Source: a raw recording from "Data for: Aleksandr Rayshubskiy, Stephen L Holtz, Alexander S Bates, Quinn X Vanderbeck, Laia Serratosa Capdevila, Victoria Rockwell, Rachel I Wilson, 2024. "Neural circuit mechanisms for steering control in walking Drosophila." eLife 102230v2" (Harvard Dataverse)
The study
The deposit holds 177 two-photon trials of the Drosophila central complex, from four experimental and four control flies. File labels suggest GCaMP6f in E-PG compass neurons (60D05) and the ATP-gated channel P2X2 in P-EN1 neurons; controls apparently lack the P-EN1 driver. All of this is inferred.

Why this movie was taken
It is one routine trial of an experimental fly, not chosen for what it shows, from a set in which pump puffs (presumably ATP) were meant to activate P-EN1 neurons while E-PG calcium was imaged. The fly is inferred to be tethered on a ball; walking is not shown. Top: green is inferred GCaMP6f, magenta the red detector (source unknown). Bottom: green dF/F of the same field, black-red-yellow-white for 0 to 2.9, relative to each pixel's 20th percentile. 250 frames, 0.2421 s each, 0 to 60.5 s. Inferred puffs at 2.7, 13.1, 29.1, 42.4 and 53.6 s, from an unlabelled channel; substance, dose and site unrecorded. Each frame averages 3 volumes of 16 planes (nominal 5 µm step), so depths overlap. Smoothed; no motion correction, so brain movement can alter dF/F. Neuropil, orientation and µm per pixel unknown.

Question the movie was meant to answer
Does the green signal change during the trial, where in the field, and does any change bear a relation to the puff times?

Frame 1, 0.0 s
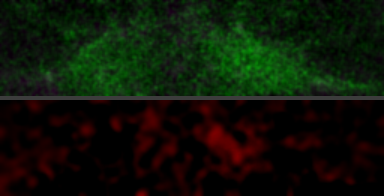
E-PG compass neurons hold the fly's sense of heading as a local "bump" of activity. In other work, each E-PG cell receives input in one wedge of the ellipsoid body and sends its axon to a glomerulus of the protocerebral bridge and to the gall. P-EN1 neurons carry signals from the bridge back to the ellipsoid body, offset by about one wedge (PMC5440168), so when turning makes one side more active they push the bump around the ring. Flies have no P2X receptors of their own, so ATP should depolarise only cells given P2X2. If the labels are right, a puff should excite P-EN1 cells, and any E-PG calcium change would reach us through the circuit, perhaps as a shifted bump.

The first inferred puff is still 2.7 s away, so this is spontaneous activity. GCaMP6f fills two broad lobes flanking a dimmer middle. They are most likely two sides of the ellipsoid body ring, part of it lying beyond the cut edge, because other flies in this set show a fuller ring; depths overlap, so this is unconfirmed. One lobe is brighter, but resting brightness also depends on expression and depth. Relative to baseline, calcium is only modestly raised, most clearly in a patch on that lobe's inner flank. This may be a weak bump, but a single noisy frame cannot establish it.

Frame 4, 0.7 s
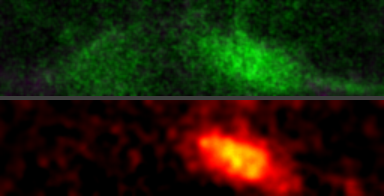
E-PG cells in one lobe become strongly active while the rest of the population stays quiet. GCaMP6f climbs through every frame, fastest between 0.5 and 0.7 s, reaching a peak dF/F near 2, so the weak patch noted earlier was probably the start of a real bump. It strengthens largely in place and extends outward along the lobe, while the opposite lobe stays at baseline. The tissue moves hardly at all meanwhile, so brain movement does not explain the rise.

This precedes the first inferred puff by 2 s, so it must be ongoing circuit activity. Ring-attractor models predict this pattern, with recurrent excitation building one peak while broad inhibition suppresses the rest. The trigger could be a turn bringing the bump here, or walking strengthening it; neither is visible.

The one-sidedness supports the ellipsoid body reading: imaging of the bridge shows a bump in each half (PMC5440168), whereas the ellipsoid body carries just one.

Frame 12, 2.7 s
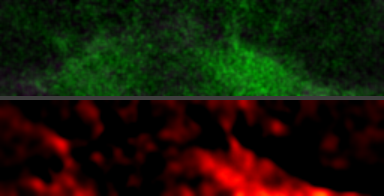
The E-PG bump peaks at about 1.0 s, drops, and slides outward along its lobe before it is lost. GCaMP6f dF/F approaches the scale limit of 2.9 and falls sharply by 1.5 s. The inner end then fades while the outer part holds its strength and even rebounds, to nearly 2, at 2.2 s. The centre of activity lies clearly farther outward by 1.9 s, before the tissue moves, so the bump really shifts; the opposite lobe never lights up. This looks like one bump rotating slightly, as in a small turn, rather than firing simply tapering off. In other work bump amplitude varies with turning speed (PMC5440168), so changing movement could also explain the dip and rebound, but walking is unseen.

The signal falls by about half at 2.4 s and by more than half overall by 2.7 s, while the tissue itself shifts: the lobes' upper borders and the outer process move together. The sharp-edged dF/F along that border therefore reflects motion, not calcium. Both the fall and the shift began by 2.4 s, before the inferred puff at 2.7 s, so neither shows P-EN1 activation. This frame coincides with the puff, too early to judge a response.

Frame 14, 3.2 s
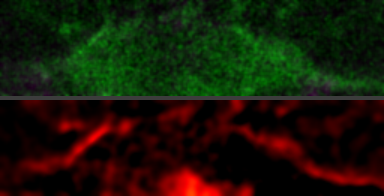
The E-PG bump is gone from its lobe, and a new patch of raised GCaMP6f appears between the two lobes within half a second of the first inferred puff, the first candidate for a puff-related response. At 2.9 s, dF/F is weak almost everywhere as the lobes rise back from their displaced position. The lobe's loss remains when the displacement is allowed for, so E-PG firing there really ceased, completing a decline that began before the puff.

By 3.2 s both upper borders have shifted past their resting place, so the thin dF/F outlines along them and the outer process are displacement. The midline patch, with dF/F just over 1, is a solid area rather than an outline, but it lies at the cut edge of the field, where motion could carry brighter tissue into view. Alternatively, P-EN1 drive might be raising a bump there, while broad inhibition keeps the previously active lobe at or below baseline. The puff could also have jolted the brain, but movement began before it. Persistence once the tissue settles would favour calcium.

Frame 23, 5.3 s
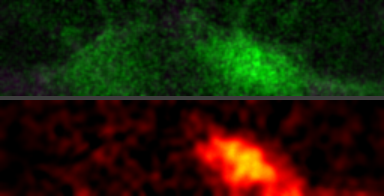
E-PG activity returns from the midline to the lobe that was active at 1 s, re-forming a strong bump there. The midline patch passes the persistence test. It peaks at about 3.4 s and decays gradually, and at 4.1 s, when the tissue is back near its resting position and the displacement outlines have faded, it still holds about half its peak. That favours calcium over motion, so an E-PG bump probably formed at the midline after the first inferred puff, as P-EN1 drive could cause, although the bump in the lobe was already failing beforehand.

GCaMP6f in the usual lobe is faintly raised from 4.6 to 5.1 s, as the midline patch fades, then climbs to a dF/F of about 1.7 by 5.3 s, while the opposite lobe stays near baseline. The borders hold almost still during this surge, so motion cannot explain it. The overlap suggests a hand-over between the two sites, but no intermediate position is seen, so the bump may jump or pass through tissue beyond the cut edge.

The return comes about 2.6 s after the puff, late for direct P2X2 drive. Because a similar bump arose before any puff, it may be spontaneous, or sensory cues may be restoring the old heading once the drive ends.

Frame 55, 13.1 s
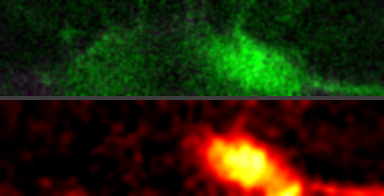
E-PG activity keeps waxing and waning in the same lobe, with no inferred puff until the end of this stretch. GCaMP6f dF/F peaks near the scale limit at 5.8 s, weakens at 6.6 s, surges again to the limit at about 7.8 to 8.3 s, sinks to a weak but clear residue around 10.7 s, and is strong again by 11.9 s, while the opposite lobe stays near baseline. The signal then more than halves by 12.6 s and is already regrowing at 12.9 s. This makes the 5.3 s rise look less like a delayed puff response and more like one of a series of spontaneous surges.

The bump returns to nearly the same place, so heading may be roughly steady while bump strength varies, perhaps with bouts of walking. The residue between surges shows that E-PG activity here need not fall silent to be rebuilt. By 13.1 s its centre lies farther outward than at 11.9 s. The outer process brightens with the strong surges even while the tissue barely moves, so it probably contains neurites of active E-PG cells.

The second inferred puff coincides with this frame, so any response must be judged against a strong and growing bump.

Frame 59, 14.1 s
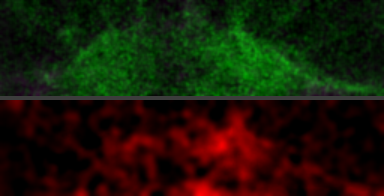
The E-PG bump shifts toward the inner end of its lobe as it strengthens, then collapses, all within a second of the second inferred puff. The outer end loses GCaMP6f signal first, while the inner part reaches the dF/F ceiling at 13.6 s. It is still strong at 13.8 s, yet by 14.1 s only a faint residue remains, with a weak patch at the cut edge near the midline. The opposite lobe also rises faintly, from about 13.8 s.

The inward shift reverses the earlier outward drift, but it began by 12.9 s, before the puff, and heads for the part of the lobe away from the cut edge. A spontaneous turn explains it at least as well as P-EN1 input, although it quickens after the puff. The midline patch is the better link, because it recalls the first puff, but it comes nearly a second after this one and is less than half as strong. P-EN1 drive may have met a strong bump that resisted displacement; spontaneous turning and collapse remain possible.

The last drop, to about a quarter in one frame, is near the fastest GCaMP6f decay would normally allow, so E-PG firing probably stopped abruptly. The lobe outlines stay broadly in place, but a shift in depth could exaggerate the fall.

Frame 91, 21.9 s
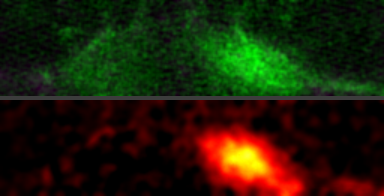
E-PG activity rebuilds a bump in its usual lobe three times with no inferred puff in this interval. GCaMP6f is near baseline there from 14.6 to 15.6 s, strong at 16.8 s and nearly lost at 18.2 s. It flares again for about half a second at 18.5 to 18.7 s, is essentially gone at 19.2 s and is strong again by 21.9 s. The 19.0 s drop, to about a quarter in one frame, is as fast as the one at 14.1 s, so abrupt collapse alone is no evidence for P-EN1 drive.

The outlines at 20.7 s, along both upper borders and the outer process, are brain movement. The tissue is displaced in the same direction as at 3.2 to 3.4 s, and farther, yet the midline at the cut edge stays at baseline. Such displacement therefore does not create a midline patch, which strengthens the calcium reading of the one after the first puff.

A ring attractor that fell truly silent should forget its position. Returning to one place suggests that sensory input re-anchors the bump, that weak activity persists below detection, or that the bump leaves the imaged tissue and returns. The opposite lobe stays at roughly twice its usual level until about 15.8 s, so a weak bump may have passed there, though tissue shifts make this uncertain.

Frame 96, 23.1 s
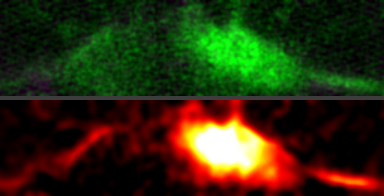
The E-PG bump strengthens and its peak moves inward toward the midline, with no inferred puff for nearly 10 s. GCaMP6f rises steadily through 22.6 s, when the inner part of the lobe catches up with the former peak. That inner part reaches the dF/F ceiling first, at 22.8 s, and by 23.1 s saturation hides the true maximum. The opposite lobe's interior stays quiet.

Brain movement contributes from 22.8 s, when the opposite border and outer process become outlined. However, the inward spread began earlier, and the thin process rising from the active lobe barely moves sideways, so the bump shifts relative to the tissue. That process brightens from 22.4 s and may hold neurites of active E-PG cells.

Growth with a small shift fits a turn, with ordinary P-EN input moving the bump, though walking is unseen. It resembles the inward shift around 13.1 to 13.6 s and needs no puff, so shifts of this kind are part of the circuit's own activity. The midline at the cut edge stays dark throughout.

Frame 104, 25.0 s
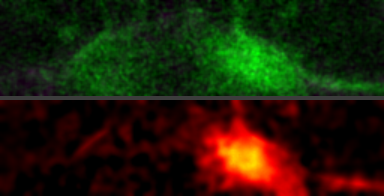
The E-PG bump tops out at about 23.1 to 23.6 s, then weakens and retreats outward along its lobe, undoing the inward shift. GCaMP6f dF/F stays saturated in the inner part through 23.8 s. That end then fades fastest, and by 25.0 s the peak is below 2 and centred farther from the midline. The retreat remains when the tissue's own displacement is allowed for. The decline takes over a second, so E-PG firing probably tapers.

Growing inward and shrinking outward without a puff suggests a small turn and return, or unequal recruitment of neighbouring E-PG wedges. Movement outlines also peak near 23.3 s and are almost gone by 24.8 s. Aligning the tissue does not remove the surge, so it is mainly calcium, though a depth shift could add to it; both might accompany a walking bout.

A patch beyond the bump's inner end, at the field border opposite the cut edge, flares with it at 23.3 s. It may be neighbouring wedges or E-PG neurites recruited by the surge. The midline at the cut edge, where signal appeared after the first puff, stays dark although the tissue is displaced farther in the same direction than it was then. This again argues that the earlier midline patch was calcium.

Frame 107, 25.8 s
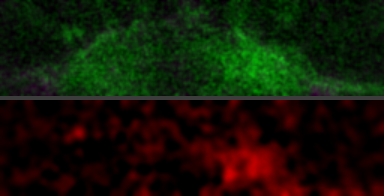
The E-PG bump switches off almost in place, completing the decline that began after 23.8 s. GCaMP6f dF/F in the active lobe falls from nearly 2 at 25.0 s to mostly just above 1 at 25.3 s and below 1 by 25.5 s, leaving a patchy residue at 25.8 s. The main drop halves the signal in about 0.4 s, close to typical GCaMP6f decay, so the earlier taper probably ended with E-PG firing falling steeply and the sensor then clearing. The processes above and beside the lobe dim too, as expected if they hold neurites of those cells, though less brain movement could contribute.

The opposite lobe does not light up, so the bump shows no sign of crossing to it; lower drive, perhaps as walking stops, or travel beyond the cut edge remains possible. This collapse comes over 12 s after the last inferred puff, so bumps clearly end unaided, although the 14.1 s drop was more abrupt.

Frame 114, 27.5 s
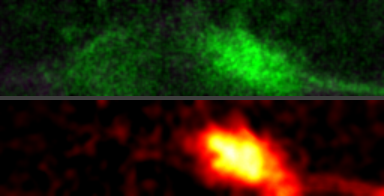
E-PG activity sinks to a low level by 26.2 s without falling fully silent, then reignites in the same lobe within about a second, well before the next inferred puff at 29.1 s. Averaged over the lobe, GCaMP6f dF/F holds at about 0.2 to 0.3 until 26.7 s, clearly above the 0.1 or less reached in the quietest gaps. It is about 1 in a small inner patch at 27.0 s, spans much of the lobe by 27.2 s and nears the ceiling by 27.5 s. Signal appears within the lobe first and reaches the cut edge later, so the bump grows in place, which weakens the idea that it leaves the imaged tissue and returns. The residue sits where the bump reforms, so here weakly active E-PG cells could carry the position, with recurrent excitation amplifying them once drive returns. The opposite lobe stays at baseline, as broad inhibition would produce.

Brain movement outlines the opposite border at 26.7 to 27.0 s but has largely gone at the peak, so motion cannot explain the surge. It may mark a walking bout that boosts the bump, though other surges began in still tissue. The outer process stays bright without those outlines, better supporting active E-PG neurites there.

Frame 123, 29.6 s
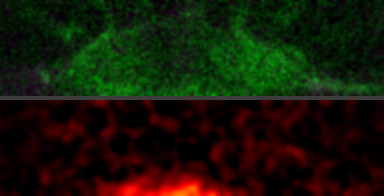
E-PG activity leaves its usual lobe and appears at the cut edge between the lobes, within half a second of the third inferred puff. The bump peaks at 27.7 s and stays strong through 28.7 s, but is already weakening by 28.9 s, before the puff at 29.1 s. Averaged over the lobe, GCaMP6f dF/F is still near 0.7 at 29.4 s, as midline signal first rises, then falls to about a fifth by 29.6 s, so E-PG firing probably stopped abruptly. A new patch, above 1.5, now extends from the midline under the inner part of the opposite lobe.

The upper borders show no displacement outlines, and the midline was dark until after the puff, so sideways motion is a poor explanation, though a depth shift remains possible. P-EN1 drive could ignite a bump at a new position while broad inhibition silences the old one. The patch lies where signal appeared after the first puff and, weakly, after the second, and no such midline signal arose between puffs. That recurrence favours a puff effect over a spontaneous turn, which could still do this by chance. Persistence is the next test.

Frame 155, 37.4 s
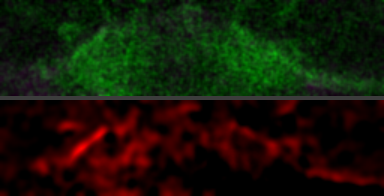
The E-PG bump stays at the midline past the third puff, then fades, and its usual lobe remains nearly silent for the rest of the interval. The cut-edge patch peaks at about 29.9 s and passes the persistence test: GCaMP6f dF/F is still near 1 at 30.9 s, 1.8 s after the inferred puff, which favours calcium over a passing jolt. Its centre has shifted back toward the usual lobe, so it is not simply travelling onward. It keeps fading as the brain shifts at 31.5 to 32.0 s, and by 32.3 s little remains.

The usual lobe shows only a faint flicker at about 33.8 s. The opposite lobe then rises weakly and broadly from 34.4 s, peaking at about 36.0 s and nearing 1 along its cut edge, without strong border outlines. This could be a weak bump relocated around the ring, its usual site left silent by inhibition. P-EN1 drive could have started that relocation, but an ordinary turn, or rest with low activity, fits too.

By 37.4 s brain movement outlines the opposite lobe's border and the outer process, so the spread of signal there is partly displacement.

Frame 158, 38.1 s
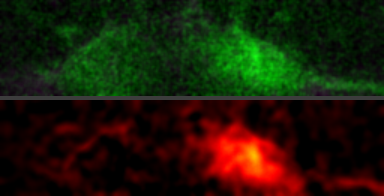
The E-PG bump reignites in its usual lobe after several seconds of near silence there, with the next inferred puff still over 4 s away. GCaMP6f is only patchily raised on the lobe's inner side at 37.7 s, reaches a dF/F near 1 by 37.9 s and exceeds 1.5 by 38.1 s. The early signal includes a hot spot at the inner end, but the peak then settles farther outward while the lobe barely moves. The bump may therefore be swinging back from the midline side, or neighbouring wedges may be recruited in sequence.

The opposite lobe's faint signal fades as this one ignites, as expected if broad inhibition lets one bump win, although its border outlines also weaken, so some of that loss is settling motion.

Any relocation after the third puff was therefore temporary. Sensory cues or surviving weak activity probably restored the old position. Movement just before this surge, as at 27 s, is compatible with a walking bout, but several earlier surges arose in still tissue.

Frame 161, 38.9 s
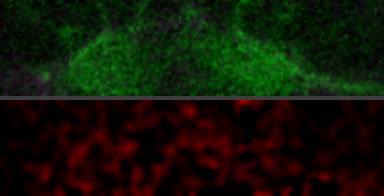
The E-PG bump collapses almost as soon as it has formed, with no inferred puff nearby. GCaMP6f dF/F peaks at 38.1 s and is about 1.3 at 38.4 s, when the inner flank has begun to fade but the peak stays put. It falls below 1 by 38.6 s and reaches noise level by 38.9 s. Losing about half the signal per frame is near GCaMP6f's own decay, so E-PG firing probably stopped abruptly at about 38.4 s. The outer process dims too, consistent with neurites of those cells.

No midline patch appears, and the opposite lobe brightens only faintly. Its border sharpens as it does so, so a depth shift may contribute to that and exaggerate the loss. The bump shows no sign of moving elsewhere in view; failing excitatory drive, perhaps as a brief walking bout ends, is a plausible guess.

This unpuffed ending contrasts with that after the third puff, where the lobe lost four fifths of its signal in one frame while a bump arose at the midline. Rapid decay alone does not mark a puff effect, because the 19.0 s drop was also steep; the new midline bump is the distinguishing feature.

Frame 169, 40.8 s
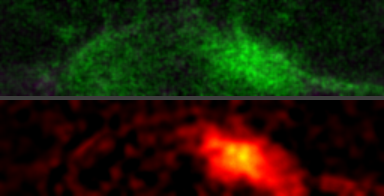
The E-PG bump reignites in its usual lobe about 2 s after collapsing, still more than 1.5 s before the next inferred puff. GCaMP6f shows only a faint, broad rise there at 39.1 s and a weak trace through 40.1 s. It then exceeds 1 by 40.6 s and approaches 2 by 40.8 s, growing around a nearly fixed centre and spreading both inward and outward. The opposite lobe's interior stays near baseline, as broad inhibition would produce.

The trace is weak, but averaged over the lobe it exceeds the level of the truly silent gaps, and it lies where the bump returns, mildly favouring surviving activity as the memory of position; sensory re-anchoring remains possible. Recurrent excitation could amplify it once drive returns.

Brain movement outlines the outer process at 39.8 to 40.1 s and has largely settled by 40.6 s, so motion cannot explain the surge. Movement also preceded ignition at 27 and 38 s, but surges at 0.7, 5.3 and 16 s began in still tissue, and the brain moves often, so a link to walking bouts is unproven. The process brightens at 40.8 s, after the lobe, consistent with active E-PG neurites.

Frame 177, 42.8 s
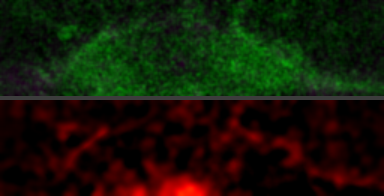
The E-PG bump jumps from its usual lobe to the midline just after the fourth inferred puff, repeating the third puff's sequence. GCaMP6f in the lobe peaks at about 41.5 to 41.8 s but is already fading at 42.0 s, so the puff at 42.4 s did not start the decline. The lobe is below 1 at 42.5 s with the midline still dark; by 42.8 s it is near noise, while a patch above 1 spans the cut edge between the lobes.

Border outlines were stronger at 41.1 to 41.8 s without any such patch, so sideways motion explains it poorly, though a depth shift could contribute. The unpuffed collapse at 38.9 s left no patch either. In other work, ATP on P2X2-expressing P-EN cells repositions the bump. A puffer exciting the same P-EN1 cells each time would explain the repeated location, with inhibition perhaps finishing off a weakening bump. Chance remains possible, and persistence is again the test.

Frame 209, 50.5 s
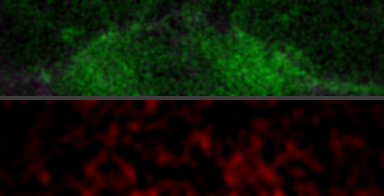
The E-PG bump moves from the midline into the opposite lobe after the fourth puff, then reappears in its usual lobe. The midline signal holds for about a second from 42.8 s and passes the persistence test. As it declines, GCaMP6f rises along the cut edge beneath the opposite lobe by 44.3 s and fills that lobe's inner half at 44.5 to 44.7 s, with dF/F above 1, while the usual lobe sits at its lowest level of the trial. The overlap of fading and rising signals suggests one bump travelling round the ring, not two separate events. A displacement outline on the usual lobe's outer border means motion may contribute a little.

The opposite lobe fades by 45.4 s, and from 45.7 s activity jumps to the usual lobe, reaching about 1 at 46.2 s and gone by 47.4 s. The opposite lobe then rises weakly until about 49.1 s. This alternation fits one bump competing through inhibition, or swinging as the fly turns; walking is unseen. Only a faint trace returns to the usual lobe by 50 s.

After the third puff the midline bump drifted back toward the usual lobe instead, so the puff seems to fix where the bump starts, not where it goes next. P-EN1 drive resetting the bump temporarily, with cues or turning moving it afterward, fits both.

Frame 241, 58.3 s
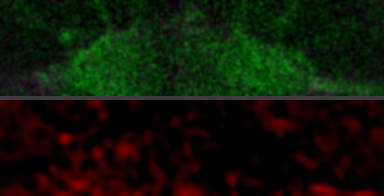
The fifth inferred puff is followed by another strong midline bump, although this time E-PG activity was low beforehand. The usual lobe carries a weak bump from 52.0 to 53.0 s, which fades to a faint rise by 53.2 s. The midline is at baseline until the puff at 53.6 s, begins to rise within one or two frames, and reaches a GCaMP6f dF/F of about 1.4 along the cut edge by 54.4 to 54.7 s, while the usual lobe's interior falls below baseline. P-EN1 drive could therefore ignite a bump as well as displace one, with inhibition silencing the rest.

The bump does not stay put. Activity spreads along the cut edge to the usual lobe at 55.6 to 55.9 s, partly motion-outlined, then rises in the opposite lobe from 56.4 s, where it exceeds 1 at 56.9 s, with the usual lobe silent, and is almost gone by 58.3 s. As after the fourth puff, a midline start is followed by a bump in the opposite lobe, which strengthens the reading of two sides of one ring. Turning might move the bump after the puff.

Strong midline signal has now followed the first, third, fourth and fifth puffs, and a weak one the second. It has not arisen away from a puff, which favours a puff effect.

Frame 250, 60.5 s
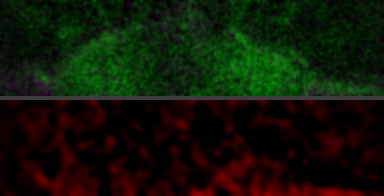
The E-PG population stays near baseline for most of this interval, then activity returns weakly toward the usual lobe as the recording ends. Through 60.0 s GCaMP6f shows only shifting noise. By 60.3 s a coherent, broad rise runs along the cut edge from the midline into the lower part of that lobe, still below a dF/F of 1, and the lobe also brightens in the raw signal. It has already thinned toward the cut edge at 60.5 s, where a strip reaching the outer process may be partly movement, so whether a full bump follows is unknown.

Signal returned to the usual lobe after each earlier puff, within about 3 to 9 s, and this may be the start of the same recovery after the fifth. This fits a temporary displacement corrected by sensory cues or surviving weak activity, though it could equally mark resumed walking.

Overall, most surges and collapses occur without puffs. The midline bumps after puffs one, three, four and five, and the weak one after puff two, are the best candidates for P-EN1 drive. In one control-fly trial, eight puffs left the bump at scattered positions, which argues against a simple mechanical effect, but a single control cannot exclude it.

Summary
E-PG neurons encode heading as a local bump of activity. In ring-attractor models, recurrent excitation sustains it, broad inhibition suppresses competitors, and P-EN neurons push it around the ring. If the labels are right, GCaMP6f here reports E-PG calcium, most likely from the ellipsoid body ring, part of it beyond the cut edge, though the neuropil is unconfirmed. Bumps repeatedly grew and faded in one lobe, peaking near 1.0, 5.8, 8.0, 11.9, 13.6, 16.8, 23.3, 27.7, 38.1 and 41.5 s, while the other lobe stayed mostly quiet. Most of these surges had no nearby puff. The bump sometimes shifted along its lobe, as at 1 to 2 s and 22 to 25 s, but usually returned to a similar place. After the first, third, fourth and fifth inferred puffs, activity appeared instead at the cut edge between the lobes (3.2, 29.6, 42.8 and 54.4 s) and lasted about 1 to 3 s; after the second a weak, later patch appeared there (14.1 s). After puffs four and five a bump then formed in the opposite lobe (44.5 and 56.9 s). Signal later returned to the usual lobe.

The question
The movie answers largely. E-PG calcium clearly changes, mainly in one lobe, as 13.1 s (strong), 25.8 s (residual) and 38.9 s (noise level) show. Many changes are unrelated to puffs, including surges at 0.7, 22.8 and 38.1 s. One change is puff-related in time and place: midline signal at the cut edge rose within about half a second of puffs one, three, four and five, weakly after puff two, and at no comparable strength away from a puff. Motion does not explain the first, because larger displacement the same way at 20.7 and 23.3 s left the midline dark. The usual bump was already weakening before puffs one, three and four, so its decline is not itself a response. In trials of experimental flies 22 and 17 most puffs also brought a bump to a fixed place for that fly, whereas in a control trial (fly 01) eight puffs left it scattered. This supports P-EN1 drive, but few trials, unseen walking, possible depth shifts and inferred labels prevent firm attribution.

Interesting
First, the bump reignites at nearly the same place after quiet gaps (38.9 to 40.8 s), and signal returns there about 3 to 9 s after puffs one to four. A weak residue in the lobe at 26 s and near 40 s suggests that surviving activity may preserve position; sensory anchoring is the alternative. I am confident of the recurrence, not its cause. Imaging with and without visual cues, at higher sensitivity, would separate these.

Second, each clear puff response starts at the midline but continues differently: back toward the usual lobe after puff three, into the opposite lobe after puffs four and five. The puff may set where the bump starts, and turning or cues where it goes. Confidence is moderate for the sequence and low for the cause; ball tracking would test it. Brain movement preceded about half of the spontaneous ignitions, no more than expected by chance, so a walking trigger is unsupported here.

Third, puff outcome may depend on bump strength: puff two met a strong, growing bump and left only a weak midline patch, while the other four met fading or low activity and gave clear midline bumps. A strong attractor might resist displacement. Confidence is low with five puffs. Puffs triggered at set bump amplitudes, in experimental and control flies, would test it.

